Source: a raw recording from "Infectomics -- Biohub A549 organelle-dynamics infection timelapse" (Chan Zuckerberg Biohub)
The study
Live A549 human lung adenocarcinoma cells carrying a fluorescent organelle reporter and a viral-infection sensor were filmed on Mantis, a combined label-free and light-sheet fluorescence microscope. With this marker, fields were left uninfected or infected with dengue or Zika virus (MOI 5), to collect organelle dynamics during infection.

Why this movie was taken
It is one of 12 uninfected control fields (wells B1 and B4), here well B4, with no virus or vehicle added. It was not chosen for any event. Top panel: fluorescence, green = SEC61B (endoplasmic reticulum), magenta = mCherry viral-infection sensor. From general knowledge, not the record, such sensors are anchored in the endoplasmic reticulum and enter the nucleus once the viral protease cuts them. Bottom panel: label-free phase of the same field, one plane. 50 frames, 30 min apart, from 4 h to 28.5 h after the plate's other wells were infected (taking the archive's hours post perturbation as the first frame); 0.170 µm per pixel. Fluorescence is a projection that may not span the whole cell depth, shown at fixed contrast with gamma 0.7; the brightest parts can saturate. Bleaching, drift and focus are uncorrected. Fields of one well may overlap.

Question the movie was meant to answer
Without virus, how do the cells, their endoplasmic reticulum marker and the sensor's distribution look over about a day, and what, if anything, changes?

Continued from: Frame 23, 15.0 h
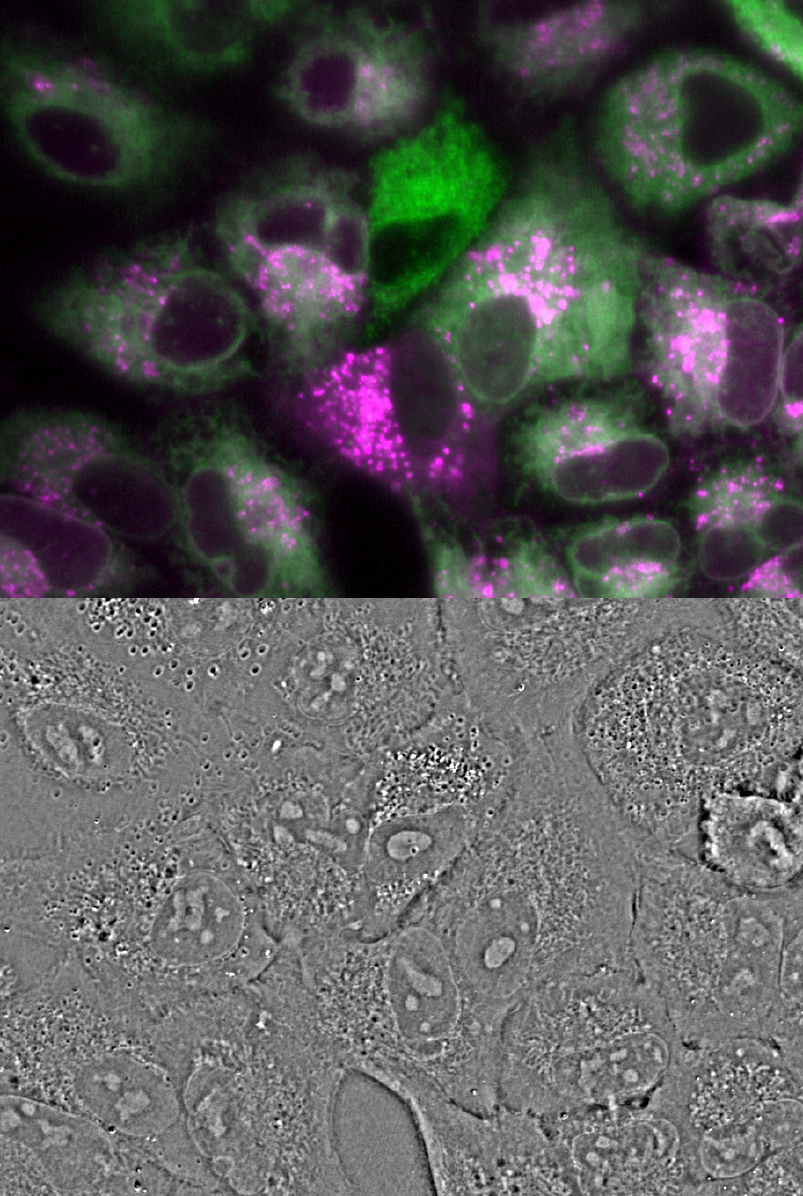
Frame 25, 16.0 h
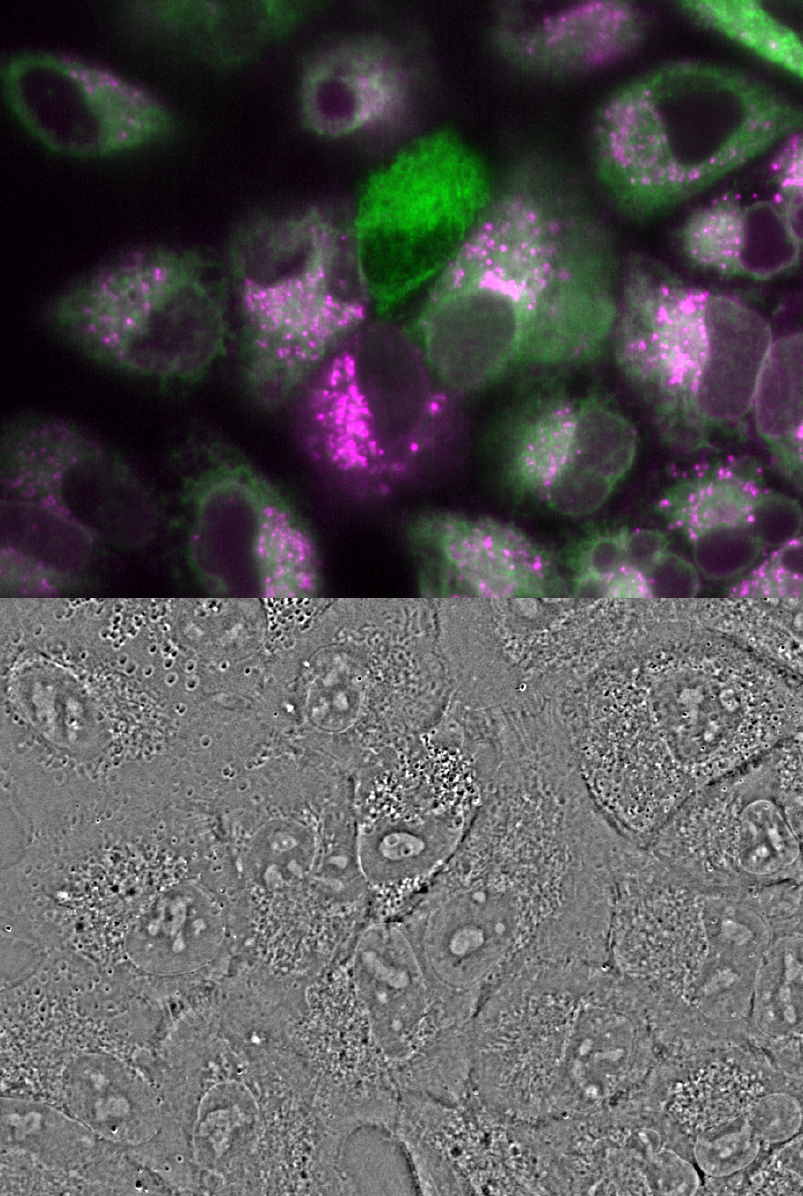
The daughters of the second division are reshaping their nuclei in what is probably early G1. The upper daughter's smooth bar-shaped nucleus turns through 15.5 h and broadens into lobes with a SEC61B-lined cleft, so the puncta no longer lie on the side away from its sister. The lower daughter's nucleus curves around its puncta, then looks split into several rounded lobes by 16 h. Centrosomal microtubules pushing on a soft new envelope could cause this, as could uneven chromosome gathering; separate micronuclei cannot be excluded.

The rounded cell at the right edge flattens by 15.5 h and has a small SEC61B-rimmed nucleus by 16 h, supporting mitotic exit, although no furrow was captured.

The brightest SEC61B cell becomes more compact, and ER strands now appear across its nucleus. Phase still shows an intact nucleus and nucleolus, so a section above or below the nucleus is likelier than envelope breakdown. The gap shrinks further, and no nucleus fills with sensor.

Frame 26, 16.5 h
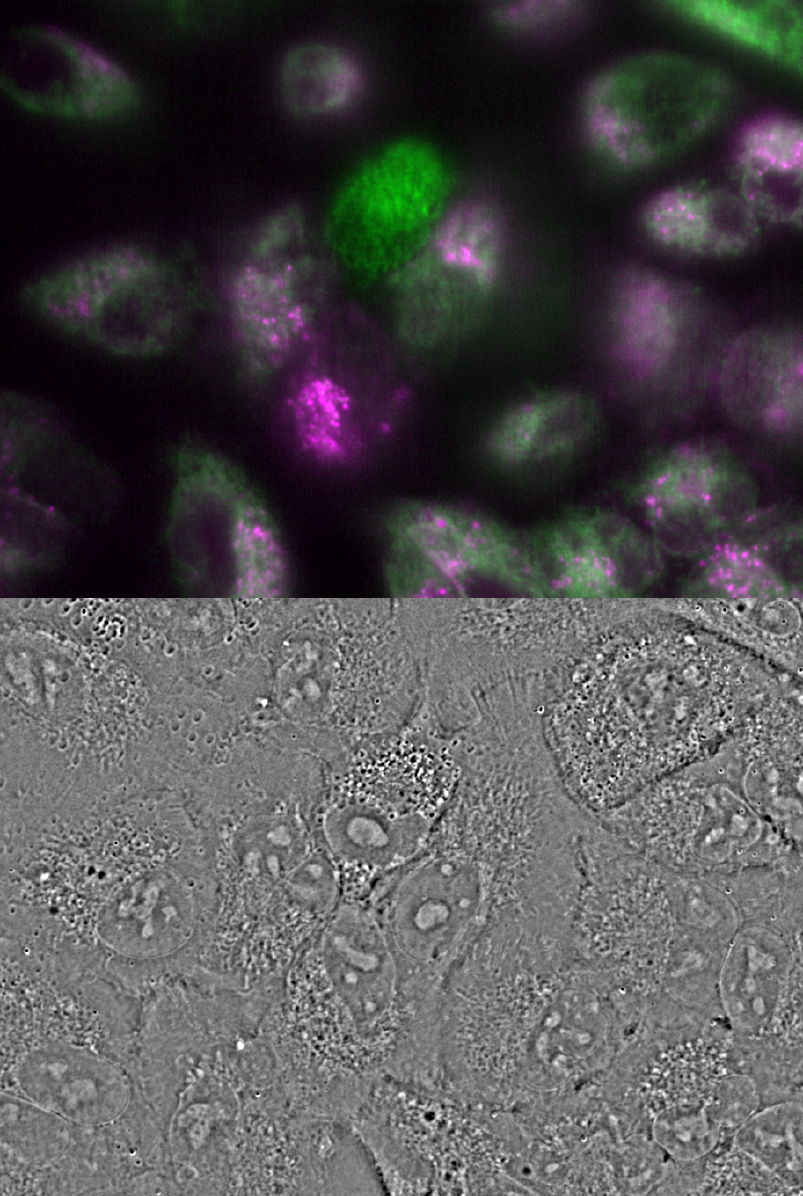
The cells change little in this interval, and the fluorescence differences mostly reflect a different optical level, probably nearer the cell tops. The broad SEC61B sheet of the cell right of the brightest one vanishes while phase still shows its cytoplasm and nucleus, so this is not ER loss. Sensor-rich perinuclear regions stay visible, most clearly in the sensor-rich cell, again suggesting that its puncta pile high beside the nucleus.

SEC61B now covers the nuclear area of the brightest cell although phase shows its nucleus and nucleolus intact, supporting ER lying over the nucleus rather than envelope breakdown. Haze across several other nuclei likewise probably comes from cytoplasm above them and is not evidence of sensor cleavage.

The puncta-rich daughter of the first visible division now shows two rounded nuclear outlines in phase, each with nucleolus-like bodies. This strengthens the case for a divided nucleus, perhaps from uneven chromosome segregation, though a thin bridge joining two lobes remains possible.

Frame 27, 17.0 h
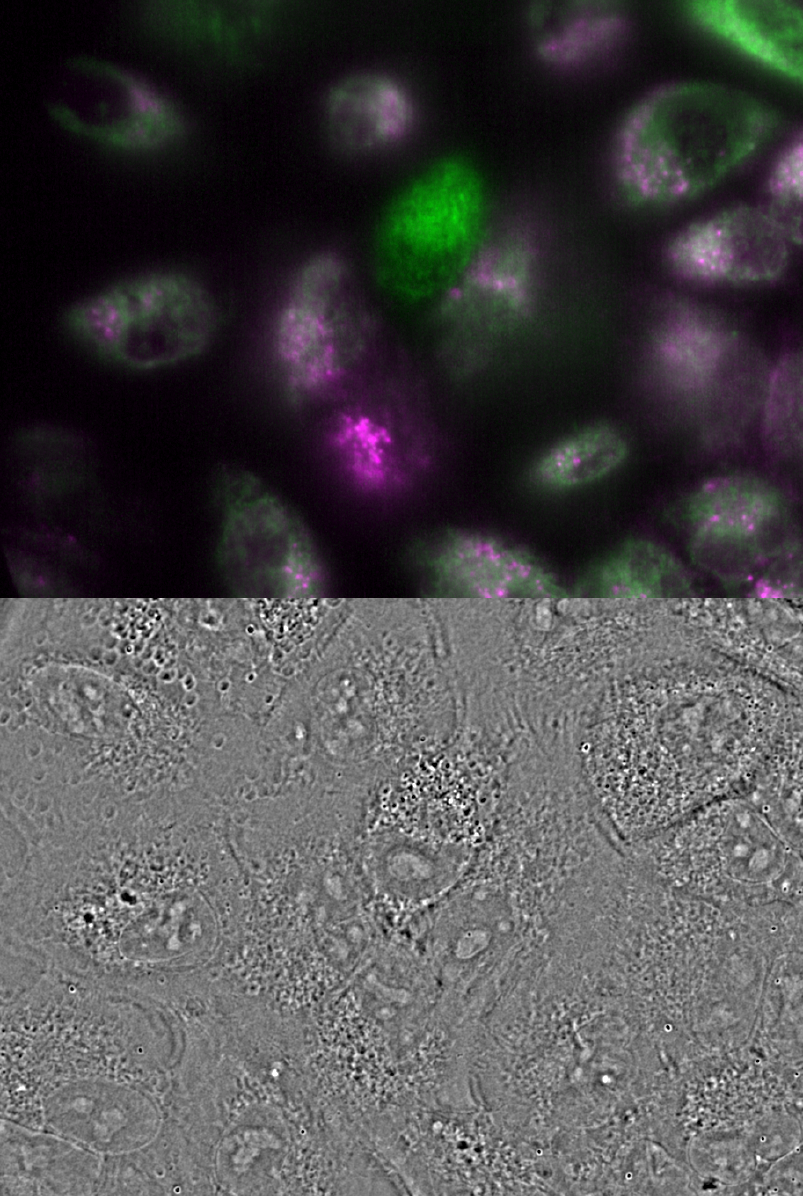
The cells show no clear new biological event in this interval. Every cell moves in the same direction with its neighbours, so this is a field shift rather than migration, and focus changes too.

The small cell below and to the right of the sensor-rich one now has a tighter, sharper SEC61B outline, with puncta beside a dark zone. This could be a higher slice through its domed body or slight contraction; phase shows no rounding. Nuclear outlines blur in phase in several cells, including the cell right of the brightest one and the puncta-rich daughter, where the suspected divided nucleus cannot be tested further. Nucleoli remain visible, so simultaneous envelope breakdown is unlikely.

The brightest SEC61B cell keeps its nucleus and nucleolus. Its SEC61B is strongest over the granule-filled cytoplasm and weaker over the nucleus, as expected if only a thin ER layer covers it. The sensor-rich cell's puncta remain clustered, and no nucleus clearly fills with mCherry.

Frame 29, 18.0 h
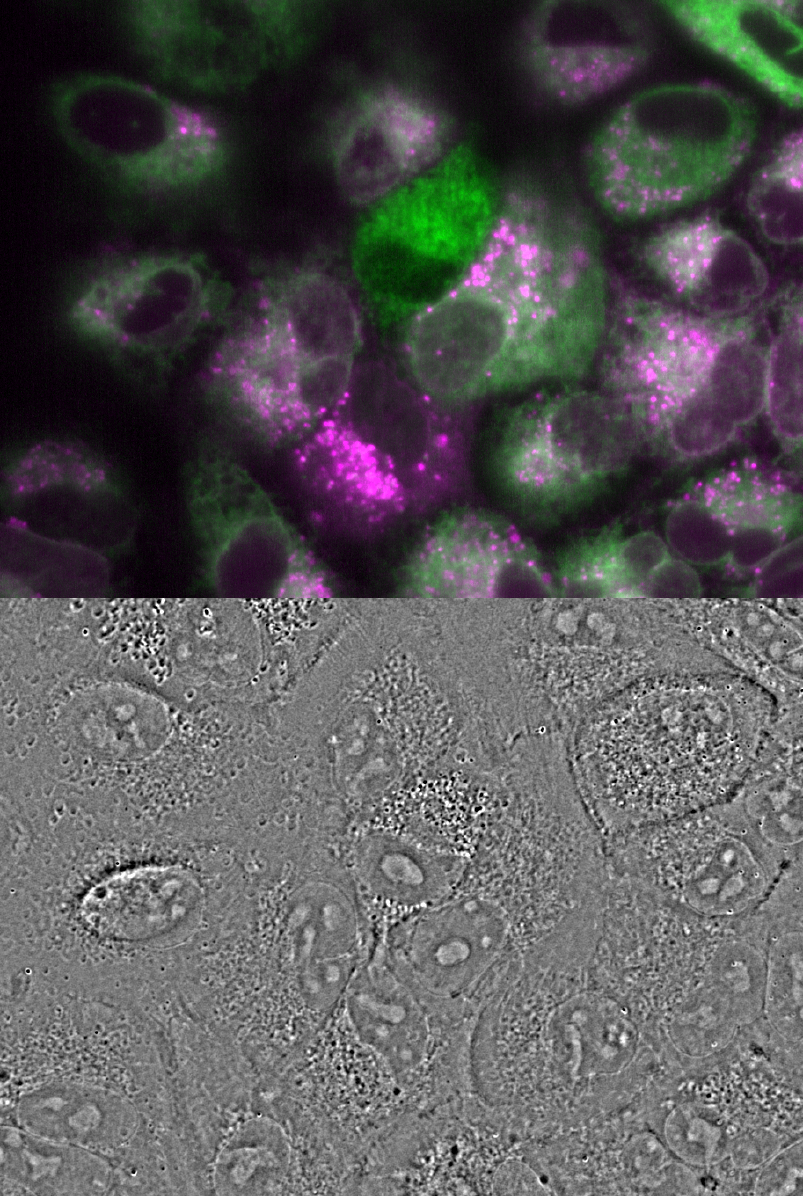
The cells' internal organisation is readable again because the optical section now passes through mid-nucleus, and it confirms healthy interphase. SEC61B surrounds a dark nuclear zone in the brightest cell, supporting ER overlying an intact nucleus earlier. The small cell below and to the right of the sensor-rich one regains a broad ER and a rounded nucleus by 17.5 h, so its tight outline at 17 h was a slice through its dome, not contraction.

The puncta-rich daughter of the first visible division has two SEC61B-rimmed nuclear profiles meeting at a shared boundary. This fits a divided or deeply lobed nucleus, although a bridge outside the section remains possible.

The granule-rich cell to its left does change: by 18 h phase shows a steep rim hugging its nucleus, and its nuclear outline is more angular, much as when it narrowed at 10.5 h. Retraction or early mitotic rounding is possible, but nucleoli persist and ER still reaches beyond the rim; the earlier episode reversed without division.

The sensor-rich cell's nucleus is clearly darker than its puncta, and no nucleus concentrates mCherry.

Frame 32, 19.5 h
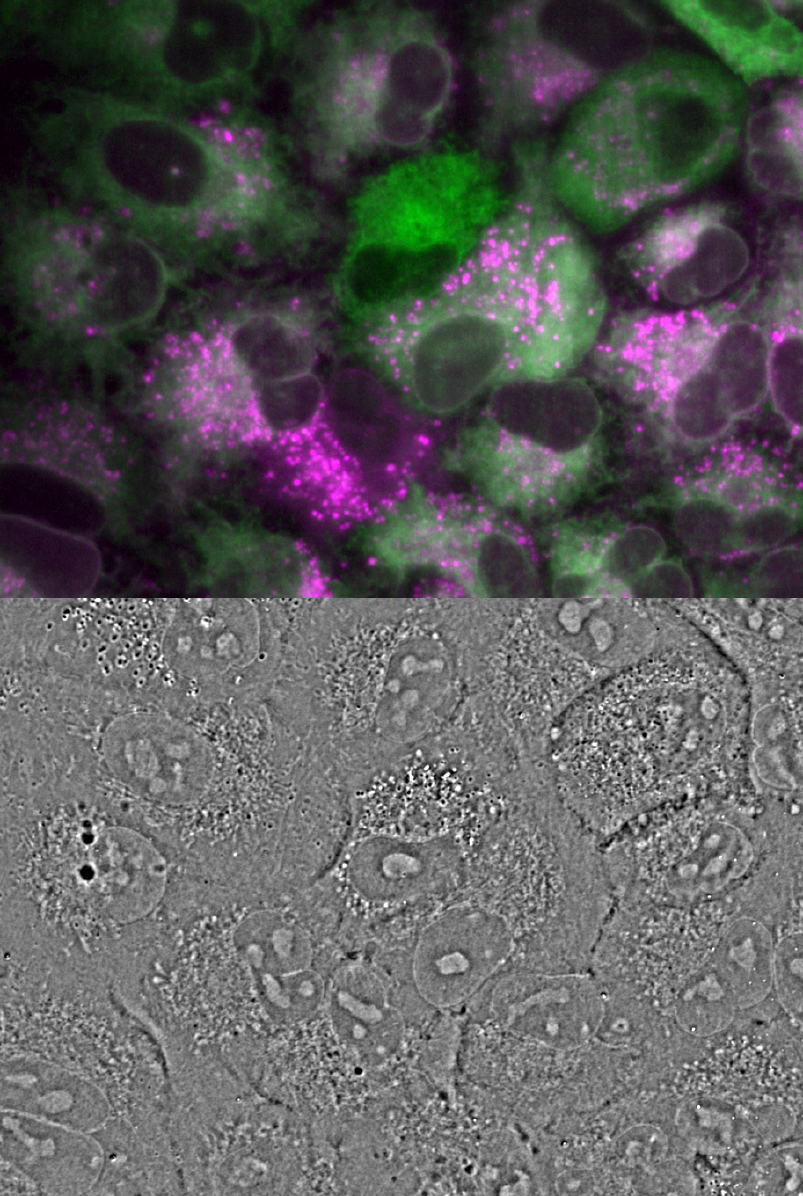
The cell above the brightest SEC61B cell turns its nucleus around its puncta and granules: the nucleus sits to their left at 18 h, below them by 19 h and to their right by 19.5 h, with nucleoli intact. In other migrating cells, dynein pulling on microtubules rotates nuclei this way; pushing by neighbours could contribute.

The granule-rich cell was not entering mitosis. Its steep rim persists at 18.5 h, recedes by 19 h and is gone by 19.5 h, leaving a rounded nucleus beside spread granules, so the retraction was transient. The dense bodies in its cytoplasm, present since about 17 h, may be large droplets or vacuoles.

The puncta-rich daughter's nucleus is probably lobed rather than divided: at 18.5 h its SEC61B-rimmed lobes join around a deep notch, and the later boundary fits another slice through that cleft.

Fine peripheral ER appears field-wide from 18.5 h, suggesting a lower section rather than ER growth. No nucleus fills with mCherry. A dot inside the upper-left nucleus carries SEC61B as well as sensor and holds its place from 18 to 19.5 h, so it is probably a tubular invagination of the nuclear envelope, a structure known to be stable through interphase (PMC9243388).

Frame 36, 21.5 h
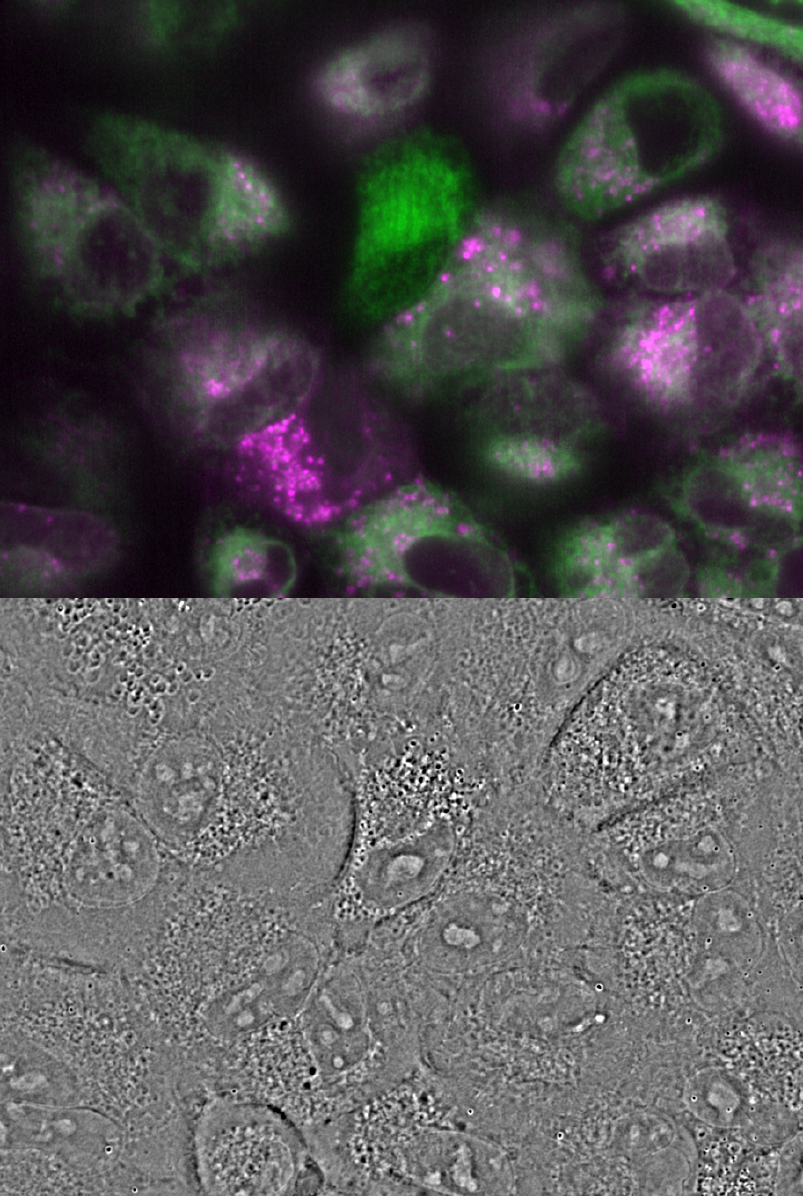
A third division is probably completing in the cell at the lower edge, below and left of the sensor-rich one. It is still spread at 20 h, draws into an angular, steep-sided body by 20.5 h, and is replaced by a compact rounded cell with another rounded margin beside it at 21 h. SEC61B then surrounds a narrow bar-shaped dark zone flanked by puncta, probably packed chromosomes. By 21.5 h the visible cell flattens and SEC61B rims a nucleus-like zone beside clustered puncta, as in the earlier daughters. The edge hides most of the likely sister and no furrow was captured, but the dark bar makes mitosis likelier than brief rounding.

The brightest SEC61B cell narrows and its left flank is steep from about 20 h, probably through contraction or pressure from the neighbouring lamella. The granule-rich cell now abuts its upper-right neighbour. Its dense bodies move from beside the nucleus to the far edge of its cytoplasm by 21 h, as transported droplets or vacuoles could; they are not seen at 21.5 h, when the focus changes.

Peripheral ER vanishes field-wide at 21.5 h, fitting a higher section rather than loss. No nucleus fills with sensor, and the dot in the upper-left nucleus stays put and carries SEC61B, fitting an envelope invagination rather than an overlying punctum.

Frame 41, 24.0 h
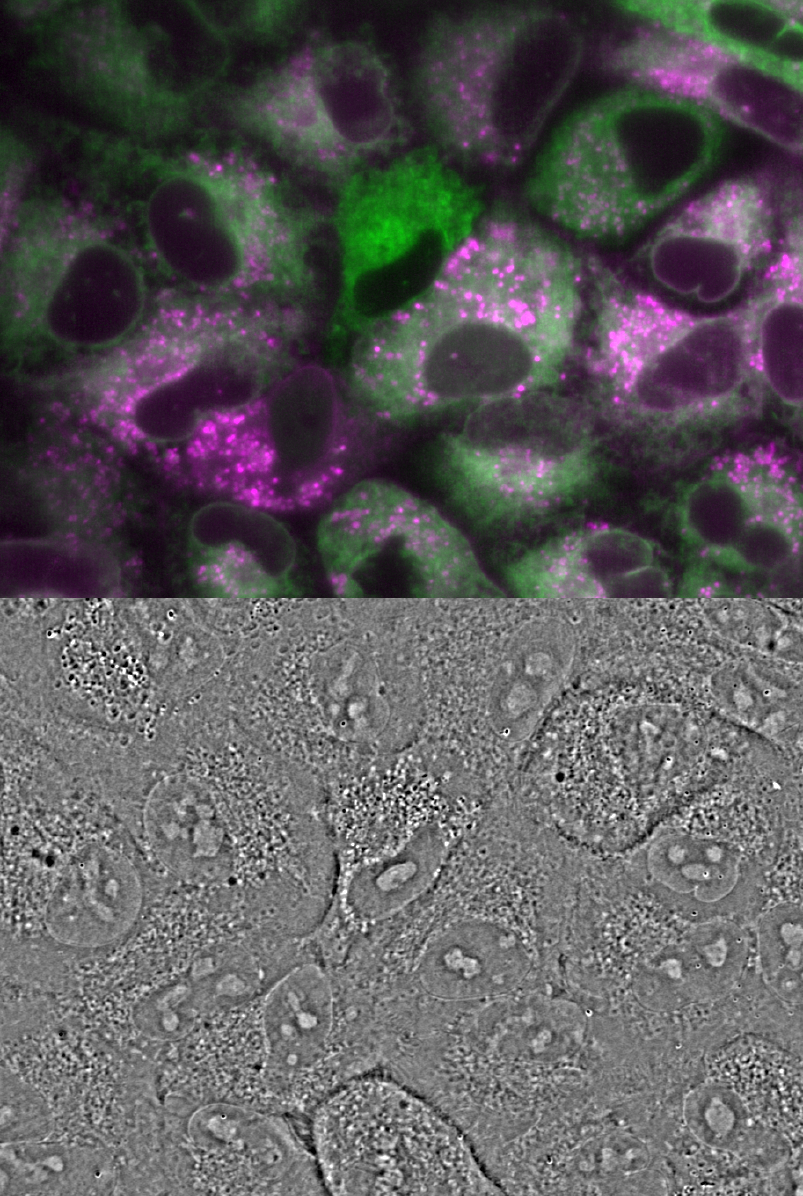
The cells are still in healthy interphase after about a day without virus. Their SEC61B fades field-wide at 22.5 h and returns as the section drops, and by 24 h mid-nuclear slices show sharply bounded nuclei that exclude most SEC61B and hold only low, even mCherry. The cell right of the brightest SEC61B cell has a greyer nucleus, but the extra signal is mostly SEC61B haze; its nuclear mCherry is no higher than in its right-hand neighbour, so this is not a sign of cleavage.

The suspected daughter from the third division flattens by 22.5 h and, by 24 h, has a SEC61B-rimmed, kidney-shaped nucleus curved around its puncta, with nucleoli, supporting mitotic exit.

Its right-hand neighbour changes quickly: its smooth oval nucleus, still present at 23.5 h, becomes an irregular dark zone by 24 h as phase shows a steep, domed margin. Early mitosis is likely, though retraction remains possible.

The granule-rich cell's dense bodies are visible again from 22 h, so they persist inside it. The steep-sided cell at upper right keeps its envelope throughout, so its shape probably reflects sustained contraction or crowding, not mitosis.

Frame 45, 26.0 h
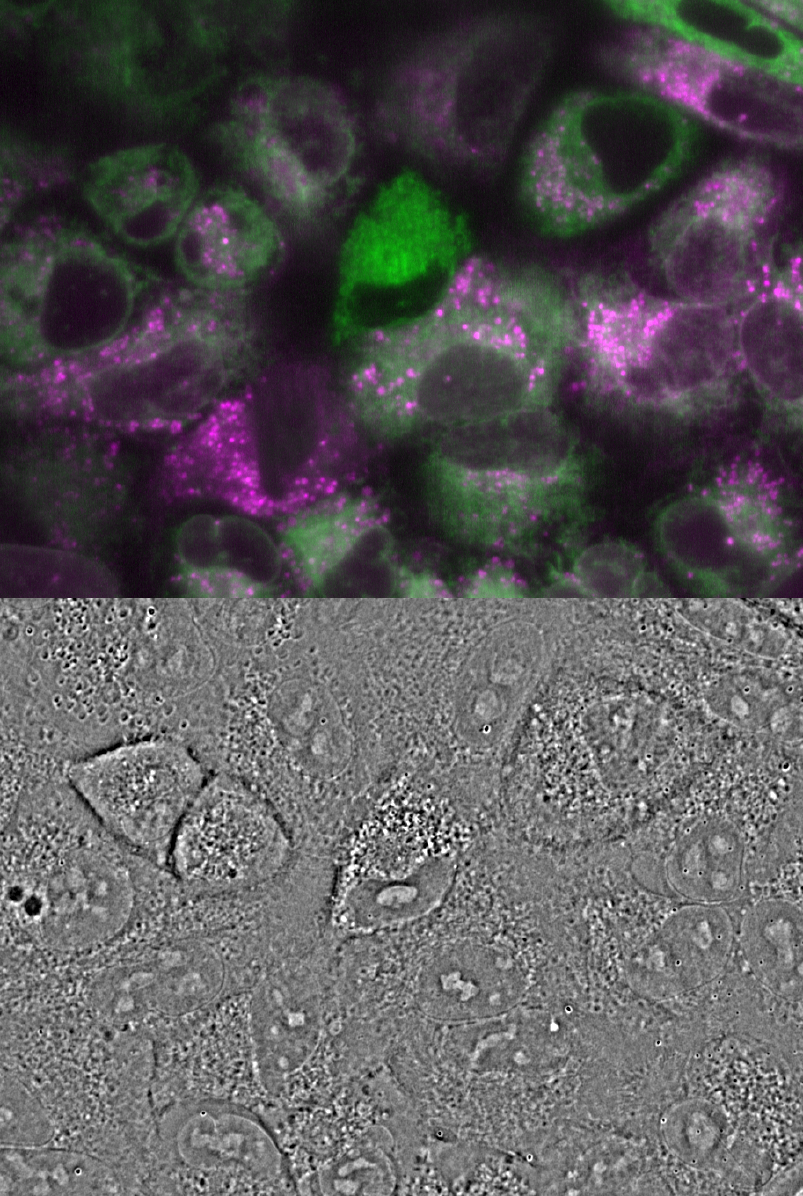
Two cells divide in this interval, so the uninfected culture is still proliferating after a day. The domed cell at the lower edge splits into two rounded cells by 24.5 h, confirming the suspected mitosis. They have flattened by 25 h, when the visible daughter has a dark nuclear zone beside its SEC61B and puncta.

A second cell, left of the brightest SEC61B cell and not one of the earlier daughters, shows more of the sequence. Its nucleus has carried a bright SEC61B- and sensor-bearing dot since 18 h; by 24.5 h a deep notch on its puncta side reaches toward that dot, and by 25 h the nucleus is waisted and its nucleoli fade in phase. The fading nucleoli fit late prophase, when microtubules are known to indent the envelope, although the dot itself long precedes it. By 25.5 h the cell has rounded, with ER around an irregular dark zone, probably condensed chromosomes. By 26 h two abutting daughters both hold puncta.

This cell's rounding withdraws it from the brightest cell, whose left flank stays steep, favouring contraction over pressure from that lamella. Peripheral ER fades field-wide from 25.5 h, fitting a higher section. No nucleus fills with sensor.

